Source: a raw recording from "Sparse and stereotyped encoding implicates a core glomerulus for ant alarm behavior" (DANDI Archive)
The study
The authors use two-photon calcium imaging in living clonal raider ants (Ooceraea biroi) to ask how alarm pheromones are represented across the glomeruli of the antennal lobe, the brain's first smell centre, and how alike this is between individuals.

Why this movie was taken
It is one of many single-odour trials (alarm pheromones, general odorants, paraffin oil control), from an ant in the unilateral alarm pheromone set; it was not chosen for what it shows. A worker, 91-98 days into adulthood, expresses GCaMP6s in olfactory sensory neurons (ObirOrco-QF2, 15xQUAS-GCaMP6s); their axons end in glomeruli, which brighten as calcium rises. The alarm pheromone 4-methyl-3-heptanone (12%) is given from 2.3 to 7.3 s. Right lobe; up is lateral, right is anterior, but the picture may be rotated or mirrored. Left: fluorescence, dim planes brightened. Right: largest dF/F among planes against the first two volumes, black 0% or less, white +157%; falls are not shown, and movement or depth drift can cause speckle, patches or bright edges. Maximum projection of 8 of 33 planes (35-140 µm deep, 15 µm apart), so depth is lost and some glomeruli may be missed. Sideways shifts corrected; bleaching not. 40 volumes, about 1.2 s apart, 0 to 47.18 s; 0.385 µm per pixel.

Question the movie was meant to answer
Does fluorescence in the antennal lobe change around the odour stimulus, and if so where, when and for how long?

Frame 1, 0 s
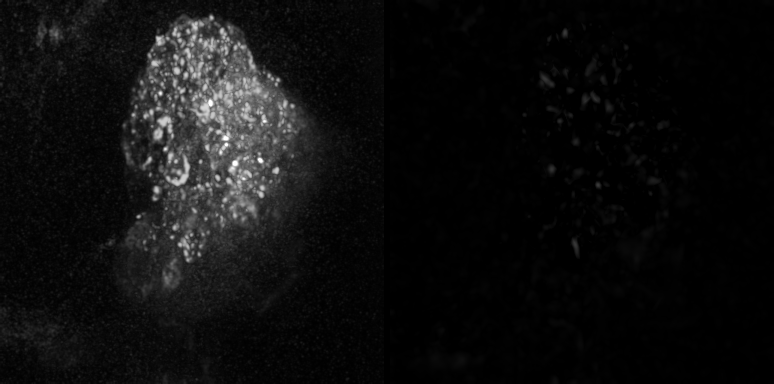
The right antennal lobe of a clonal raider ant is at rest, about 2 s before the alarm pheromone arrives. Odour molecules bind receptors, each built with the co-receptor Orco, on sensory neurons in the antenna. The resulting spikes travel down the axons and open calcium channels in their terminals, driving transmitter release onto projection neurons and local interneurons. From other work, axons sharing a receptor generally converge on one glomerulus, and this species has roughly 500 glomeruli, so an odour's identity can be read from which ones light up. GCaMP6s here reports calcium in the sensory axons, that is, the input to the lobe and not its output.

The resting fluorescence outlines a lobe packed with terminals, with many small bright spots and a few curved, thicker profiles, probably dense axon terminals or bundles with high indicator or resting calcium. Basal brightness alone does not mean activity. The dF/F map holds only faint scattered flecks; since this volume is half of its own baseline, they most likely reflect noise or slight movement. No glomerulus stands out as active. The test is whether 4-methyl-3-heptanone recruits many glomeruli or only a few, and for how long.

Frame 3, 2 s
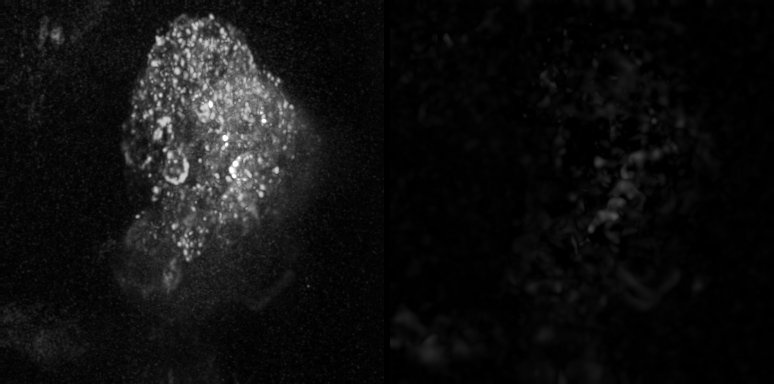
The sensory axons may be starting to respond, but this volume does not yet show a secure odour response. It was taken right around pheromone onset, when molecules have barely had time to reach the antenna and GCaMP6s, which takes hundreds of milliseconds to rise, would report only the first calcium entry.

A weak chain of patches has appeared across the central and lower (medial) lobe, broader and more connected than the flecks of the two baseline volumes, which changed place from one to the next. Several neighbouring glomeruli gaining calcium could produce it. However, a bright, curved profile has also come into view in the resting fluorescence, and faint rises appear in tissue outside the lobe, where Orco axons should not end. That favours the brain shifting in depth, perhaps because the ant moved. Calcium entry should strengthen in compact, fixed glomeruli while odour flows; a shift should jump about or reverse.

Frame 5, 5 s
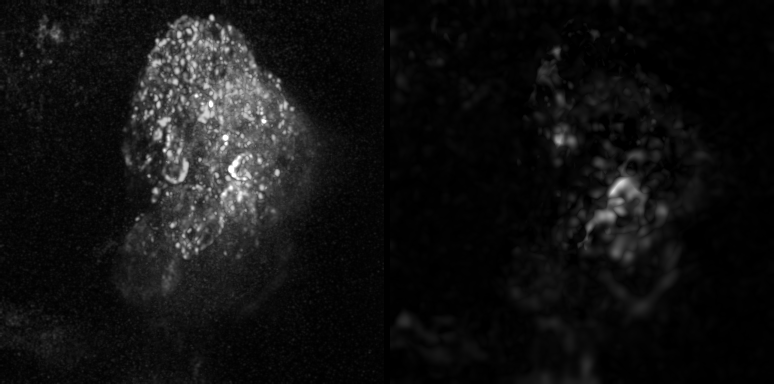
The sensory axons have probably not yet given a secure response to 4-methyl-3-heptanone, about 2.5 s after delivery began. Odour must first travel through the delivery line, and in a related study of these ants the first five volumes served as baseline because responses were not typically detected before then (PMC11265976).

A compact cluster on the posterior side of the lobe, absent at onset, appeared at 4 s and has strengthened in place. Calcium entry into one glomerulus, or a close group, could do this. However, it arose while the brain was shifting, and it lies over a string of bright resting profiles that brightened with it. In a second trial of the same odour in this ant, that spot rose only weakly and briefly. A broader medial patch also grew over these two volumes.

The strongest rise, in the central-medial chain, dipped in part and then jumped to a bright arch, while a faint angular outline outside the lobe was present, then replaced by a rod, then back. The tissue therefore probably returned to a similar depth, although calcium may add to the arch. Most of the lobe shows little rise. A response should appear as a compact patch that keeps growing as odour arrives and then fades.

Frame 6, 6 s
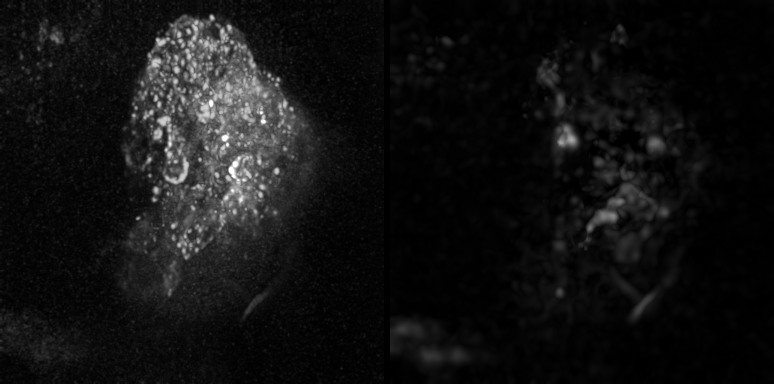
The anterior sensory axons probably begin to respond to 4-methyl-3-heptanone now, with odour still flowing. A rounded patch on the anterior side, barely visible a volume ago, has more than tripled its rise to nearly 50%, as expected when spikes from axons sharing a receptor open calcium channels in one glomerulus. The delay of more than 3 s after delivery began suits odour travel. In a second trial of the same odour in this ant, a patch within about 4 µm of this place also rose during these seconds, although movement there made its first moment hard to date. It still needs to persist.

The posterior cluster has held its place and become a compact, lobed patch, still stronger than the anterior one. Calcium in axon terminals could explain it, but it arose earlier, during the brain shift, and did not recur in that second trial, so a link to the odour is doubtful.

The central-medial arch has lost most of its rise with odour still present, while the rod outside the lobe has returned. The brain has therefore probably shifted depth again, which makes much of the arch's earlier jump look like movement, although receptor adaptation could also lower calcium. The adjoining medial strip persists and remains ambiguous. The broader medial patch has dimmed, weakening the case for calcium there.

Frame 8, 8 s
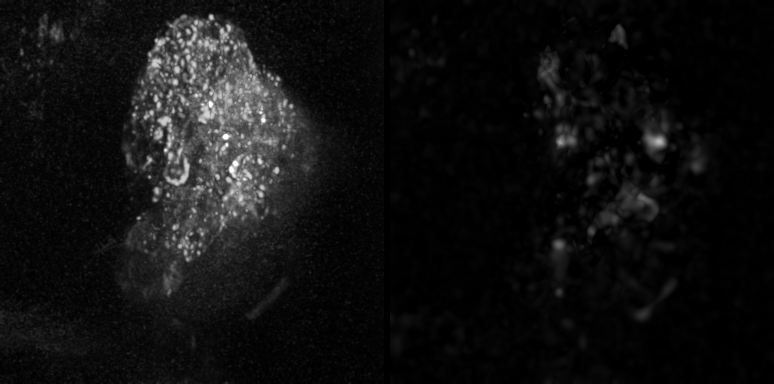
The anterior sensory axons are probably still gaining calcium. Their patch has strengthened in each of the last two volumes and is now the strongest rise in the lobe, even though delivery of 4-methyl-3-heptanone ended about a second ago. Odour still clearing from the delivery line or slow receptor unbinding could carry firing past offset. In fly sensory axons, a 5 s odour also adds a delayed calcium component that depends on intracellular stores (PMC3226658).

A posterior-medial patch, faint at 6 s, has grown at the same time. In a second trial of this odour in this ant a patch also grew there from about 7 s, so it may be a second site of odour-driven input, or tissue that moves in the same way each time. A weaker patch at the anterior edge has lasted only two volumes and is unproven.

The posterior cluster has dimmed since 6 s, as falling calcium or a change of depth could both explain. The brain is still moving: the rod outside the lobe has changed shape and faded, and the central-medial arch and medial patch rose again around odour end, then fell together with it. They remain poor evidence for calcium. A smooth decline of the anterior patch in place would favour calcium.

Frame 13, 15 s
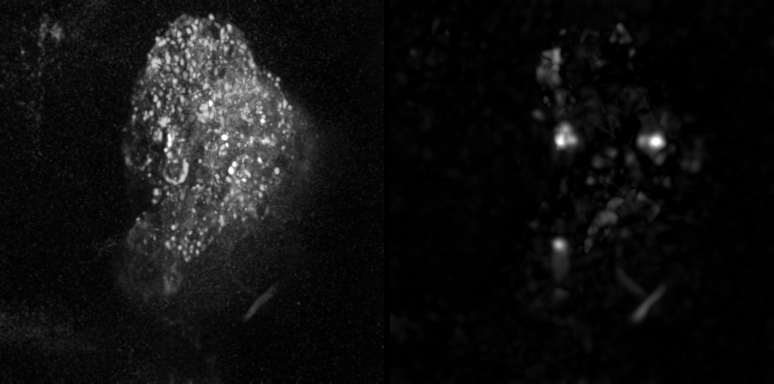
The anterior sensory axons probably hold their highest calcium about 7 s after 4-methyl-3-heptanone delivery ended. Their patch kept its place and reached a plateau of about 110-120% from 12 s to now. GCaMP6s decay alone should be too quick for this, so lingering odour, slow receptor unbinding, continued firing or calcium release from intracellular stores is more likely, if the rise is calcium.

The posterior-medial patch has also grown and persisted through the shifts, making it a better candidate for a second responding site, though movement tied to the stimulus remains possible.

The posterior cluster behaves differently. It fell to less than half of its 6 s strength by 12 s, then more than tripled in the next two volumes to rival the anterior patch. The string of resting profiles beneath it brightened in the same steps, while a ring-shaped profile beside it hardly changed. A local depth change could do this, as could spontaneous firing; nothing in its timing ties it to the odour. The rod outside the lobe also returned strongly at 15 s, although the cluster had begun rising while the rod was faint.

The central-medial strip vanished and returned roughly with the rod, so it still looks mostly like movement.

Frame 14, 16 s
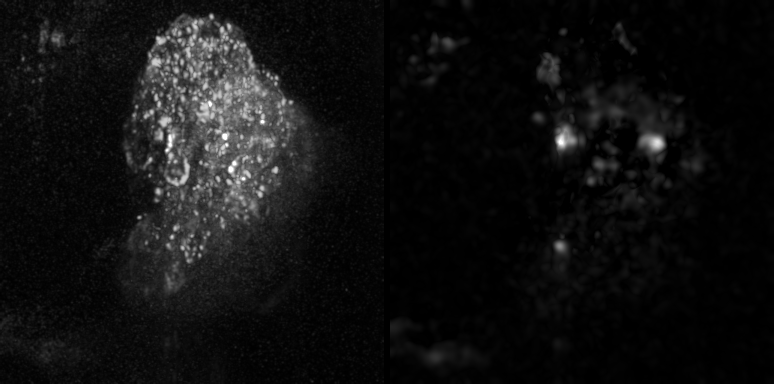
The anterior sensory axons probably still hold raised calcium almost 9 s after 4-methyl-3-heptanone delivery ended. Their patch stayed in place but is a little dimmer and more crescent-shaped. Calcium may be starting to clear there, but one volume during a shift cannot show it.

The brain seems to have shifted depth again: the rod outside the lobe and the central-medial strip vanished together, while faint rises appeared in tissue well outside the lobe. Through this, the posterior cluster kept its place, lobed form and most of its strength, so it does not follow the rod from volume to volume. That argues against the fast shifts as its cause, but not against a slower, local change of depth, since it lies over bright resting profiles that brightened with it. Spontaneous or renewed firing is another possibility; its late rise alone does not show an odour response.

The posterior-medial patch kept its compact core and lost most of its medial tail, so the core is the firmer candidate. A new diffuse arc in the central-lateral lobe is too broad and too sudden to count as glomerular recruitment yet.

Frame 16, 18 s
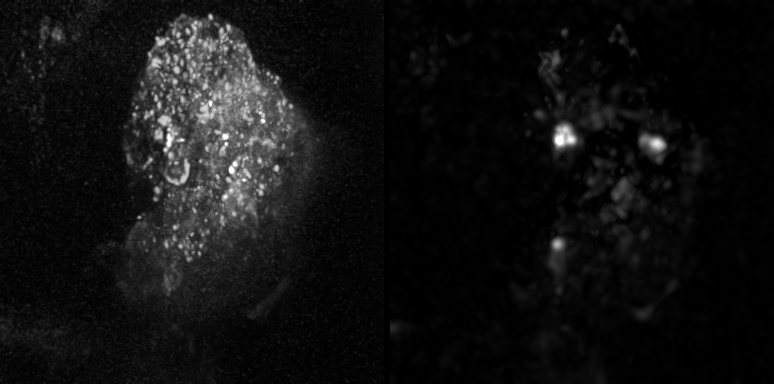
The anterior sensory axons probably hold calcium close to its level at 16 s, about 10 s after 4-methyl-3-heptanone delivery ended. Their patch is only slightly weaker than at its plateau, so its dimming at 16 s was not a sudden clearance. Flies offer a parallel: calcium in sensory axon terminals outlasts a 5 s odour by tens of seconds (PMC3226658).

The posterior cluster brightened in both new volumes, keeping its place and separate lobes, and is now the strongest rise in the lobe. GCaMP6s decay cannot produce a renewed rise, so fresh calcium or a change of depth must be involved. In a second trial of the same odour in this ant, the resting profiles at this spot grew dimmer instead, so a rise driven by the odour looks unlikely; drift or spontaneous activity fits better. One site rising while the other holds argues against a single brightness change across the lobe.

The posterior-medial core persists and its tail has returned, so that tail is intermittent. The diffuse central-lateral arc has largely faded, and a weak, irregular central patch has grown while the rod partly returned; neither yet supports new recruitment.

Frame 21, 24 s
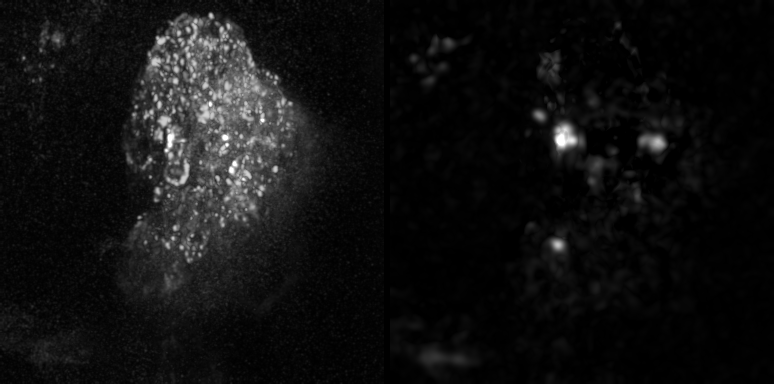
The anterior sensory axons probably still hold raised calcium almost 17 s after 4-methyl-3-heptanone delivery ended, though it seems to be clearing slowly: their patch stayed in place and has lost about a third of its greatest rise. Neither GCaMP6s decay nor a single brief burst of spikes readily explains so slow a fall; lingering odour, slow receptor unbinding or release from calcium stores might. The compact posterior-medial core also persisted while its tail came and went.

The posterior cluster is now closer to a plateau than to its earlier climb. Its lobes look merged mainly because the rise exceeds the top of the map's scale, so this is no sign that terminals joined. It also gained a faint fringe.

Slow drift is a serious rival on this side of the lobe. A small rounded spot just posterior-lateral to the posterior cluster strengthened over several volumes, as a late-recruited glomerulus might, but patches outside the lobe on the same side grew alongside it. Drift may be feeding into both the spot and the cluster. The irregular central patch has faded, so recruitment there looks unlikely.

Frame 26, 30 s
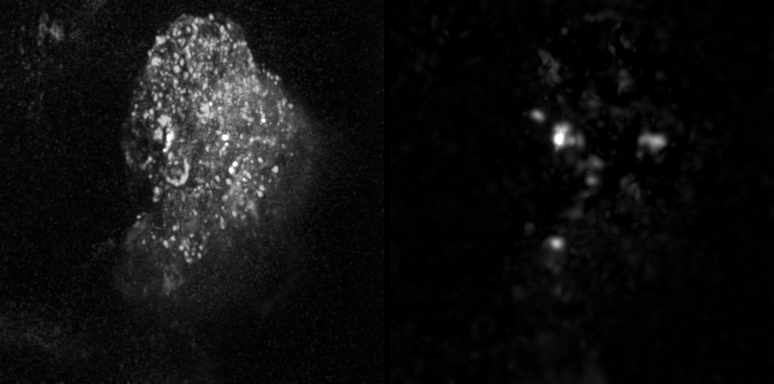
The anterior sensory axons probably still hold raised calcium about 23 s after 4-methyl-3-heptanone delivery ended. Their patch kept its place and varied little from 25 to 30 s, at about two thirds of its greatest rise, so clearance here is slow.

The posterior cluster stayed bright until about 28 s, then dimmed slightly; at 30 s its anterior-side lobe has lost most of its rise while a narrower core remains. If the lobes are neighbouring glomeruli, one set of axons could be losing calcium. The loss is confined to one volume and one side, however, and the resting profiles under the core stayed bright, so a small local shift is just as likely.

A depth shift tests the other patches: the rod returned at 25 s along with the central-medial strip, then both faded, and all the main patches, including the posterior-medial core, persisted through it. The small posterior-lateral spot also persisted while the patches outside the lobe faded. That weakens their link, but a stable late rise could still be slow drift as well as late recruitment.

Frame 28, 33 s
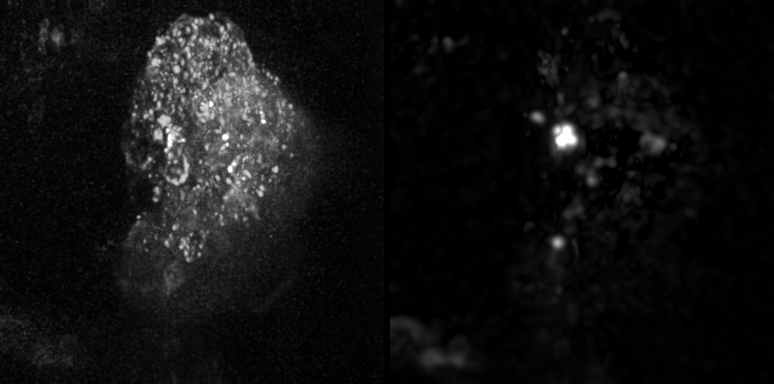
The anterior sensory axons may be losing calcium about 25 s after 4-methyl-3-heptanone delivery ended: their patch dimmed and became diffuse over two volumes, to under half of its greatest rise. That would continue the slow decline since 15 s, but the drop is abrupt and movement confuses it. The rod outside the lobe returned at 31 s and then faded, and by 33 s tissue well outside the lobe and a diffuse central-lateral arc had brightened.

The posterior cluster regained its anterior-side lobe and brightened to become much the strongest rise in the lobe, so its dip at 30 s was brief. Its core is beyond the top of the map's scale. If the change is calcium, the axons there must be gaining it anew, by firing again, by release from presynaptic inhibition or from internal stores. But it has wandered up and down with no fixed relation to the odour, and a local depth change could raise it as readily.

A depth shift could therefore raise one patch and lower the other. The posterior-medial core and the posterior-lateral spot changed little, so any shift affected the lobe unevenly.

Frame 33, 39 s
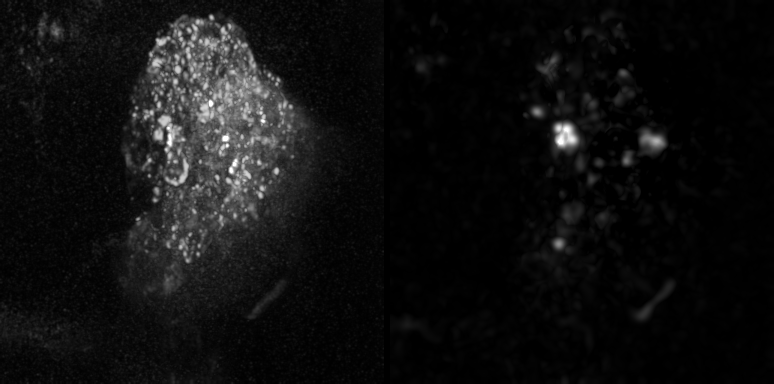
The anterior sensory axons probably still hold some calcium about 31 s after 4-methyl-3-heptanone delivery ended. Their patch became compact again by 35 s and brighter by 39 s, regaining about two thirds of its greatest rise. The dimming at 33 s is therefore better explained in part by a brief depth shift, since the tissue well outside the lobe and the central-lateral arc faded as the patch recovered. The recovery began while the rod was still faint, so the rod's return from 36 s cannot explain it all. Apart from that dip, the patch has fallen slowly since 15 s.

The posterior cluster has dimmed by about a fifth. Its lobes look more distinct, partly because less of it now exceeds the top of the map's scale. Falling calcium or a change of depth could cause the dimming. The posterior-medial core and posterior-lateral spot persist, both weaker by 39 s.

Long, fixed rises fit prolonged calcium in sensory axons best where they began as odour reached the lobe, at the anterior and posterior-medial sites. For the posterior cluster and its neighbouring spot, slow depth drift remains a serious rival.

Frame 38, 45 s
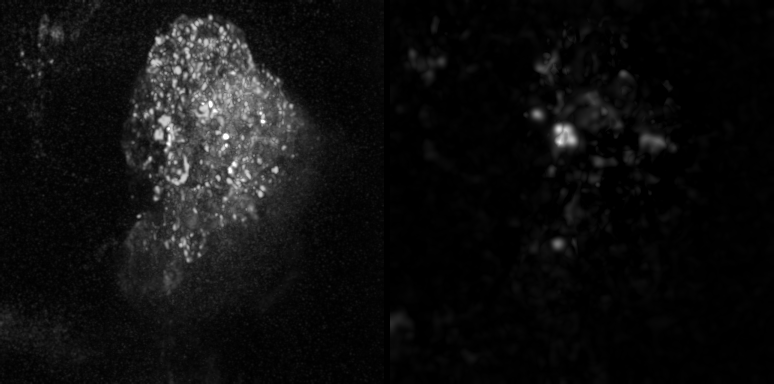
The anterior sensory axons are probably clearing calcium about 38 s after 4-methyl-3-heptanone delivery ended. Their patch has become flatter and more irregular, with about a third of its greatest rise left. Part of the dimming came before the central-lateral arc and the tissue well outside the lobe brightened by 45 s. That pairing also accompanied the reversible dip at 33 s, so movement could contribute, but the fall now continues a decline that has lasted half a minute. The posterior-medial core is weaker too, which fits slow recovery at both sites.

The posterior cluster stayed in place and kept its separate lobes, but it has lost about a quarter of its rise since 39 s. The resting profiles under it have dimmed in parallel. Calcium loss and a return toward the starting depth would both look like this. The posterior-lateral spot persists.

The central-medial strip appeared, vanished, returned and faded in step with the angular outline outside the lobe. That is strong evidence that the strip reflects repeated depth shifts rather than axon calcium. The posterior cluster changed little from one shift to the next, which argues against rapid movement as its cause but cannot exclude slow drift.

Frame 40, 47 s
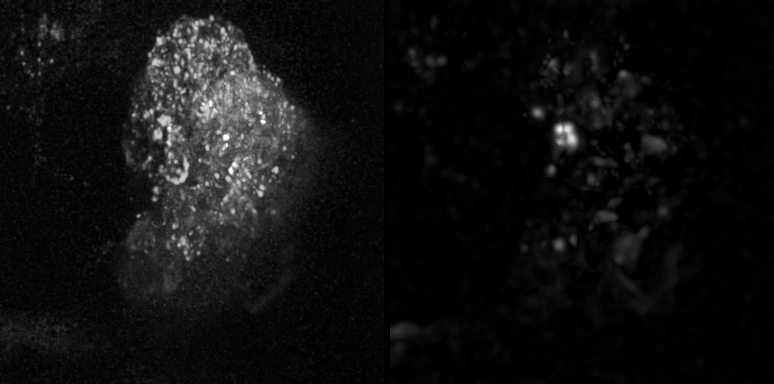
The anterior sensory axons have probably lost most of their calcium as the recording ends, about 40 s after 4-methyl-3-heptanone delivery stopped. Their patch is now weak and smooth, at just under a third of its greatest rise; another depth shift may have lowered it a little. The posterior-medial core also remains, far weaker than at its height.

In this shift the central-lateral arc and tissue well outside the lobe brightened and faded, then the angular outline returned with several medial patches. Those patches are therefore poor evidence for late recruitment. The posterior cluster kept its place and nearly all of its remaining strength, and the posterior-lateral spot persists a little weaker.

Overall, the lobe shows a few local rises. The anterior patch appeared at 6 s, was greatest at 12 to 15 s and then fell slowly, and a patch at nearly the same place rose in a second trial of this odour in this ant. This fits sparse input with a long calcium tail. The posterior-medial site also recurred. The posterior cluster, the brightest rise in this movie, did not, and it waxed and waned with its resting profiles, so drift or spontaneous activity is its likelier cause. A paraffin oil control would test whether movement tied to the stimulus adds to these rises.

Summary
Odour molecules bind receptors on antennal sensory neurons, whose spikes open calcium channels in axon terminals inside glomeruli. GCaMP6s therefore reports input to the antennal lobe, not its output. Before 4-methyl-3-heptanone arrived, the dF/F map held only scattered flecks. A rounded anterior patch appeared at 6 s, over 3 s into delivery, and a posterior-medial patch grew from about 6 to 7 s. Most of the sampled lobe showed little lasting rise, which fits sparse recruitment; in a related study this odour activated a median of only two glomeruli in older ants (PMC11265976).

The anterior patch was greatest at 12 to 15 s, after odour offset, then fell slowly, with a brief dip at 33 s, to under a third by 47 s. GCaMP6s decay alone is too fast for this. Lingering odour or continued firing could explain it, and in fly sensory axons a 5 s odour also recruits calcium from internal stores (PMC3226658). The posterior cluster became the brightest rise, but it arose at 4 s during a brain shift, fell by 12 s, climbed until about 33 s and waned. It followed the brightness of resting profiles beneath it, and did not recur in a second trial of this odour in this ant, so drift or spontaneous activity is likelier than an odour response. Repeated depth shifts, shown by the rod and angular outline outside the lobe, probably caused most central-medial changes.

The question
The movie answers this partly. Fluorescence does change around the odour, at a few fixed sites. The 0 s volume shows none of them; at 6 s the anterior patch is emerging, at 15 s it is near its greatest, and at 47 s it is weak. Its place and rise are the best supported, because a patch within about 4 µm rose in the second trial. The posterior-medial site recurred too, with a similar start. The anterior rise outlasts the odour by tens of seconds and falls to roughly half by 30 to 40 s, without fully returning to baseline. The posterior cluster, clear at 18 s and still raised at 47 s, should not be counted as odour-evoked on this evidence. Without a paraffin oil control, odour specificity is unproven, and falls are hidden.

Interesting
1. The anterior patch keeps brightening after delivery ends and takes tens of seconds to fade. Odour in the delivery line, slow receptor unbinding or calcium stores could prolong it. Confidence is fairly high that the tail is real, since a large glomerulus in another ant given 48% of this odour also took about 20 s to fall by half; it is low about the cause. Recording spikes at the antenna, or blocking store release, would separate these.

2. The brightest rise may not be a response. The posterior cluster contains several separate lobes, clear at 18 s and 47 s, which could be neighbouring glomeruli or terminal clumps coming into a sampled plane. Confidence is moderate that it is unrelated to the odour, low about whether it is drift or spontaneous firing. All 33 planes and a co-expressed calcium-insensitive marker would decide.

3. A small spot beside the posterior cluster is absent at 6 s, faint at 18 s and clear at 33 s and 47 s. It could be a glomerulus recruited late by lingering odour or ongoing network activity. Confidence is low, because drift could bring a bright terminal into a sampled plane. Longer odour pulses, paraffin oil trials and all planes would test this.

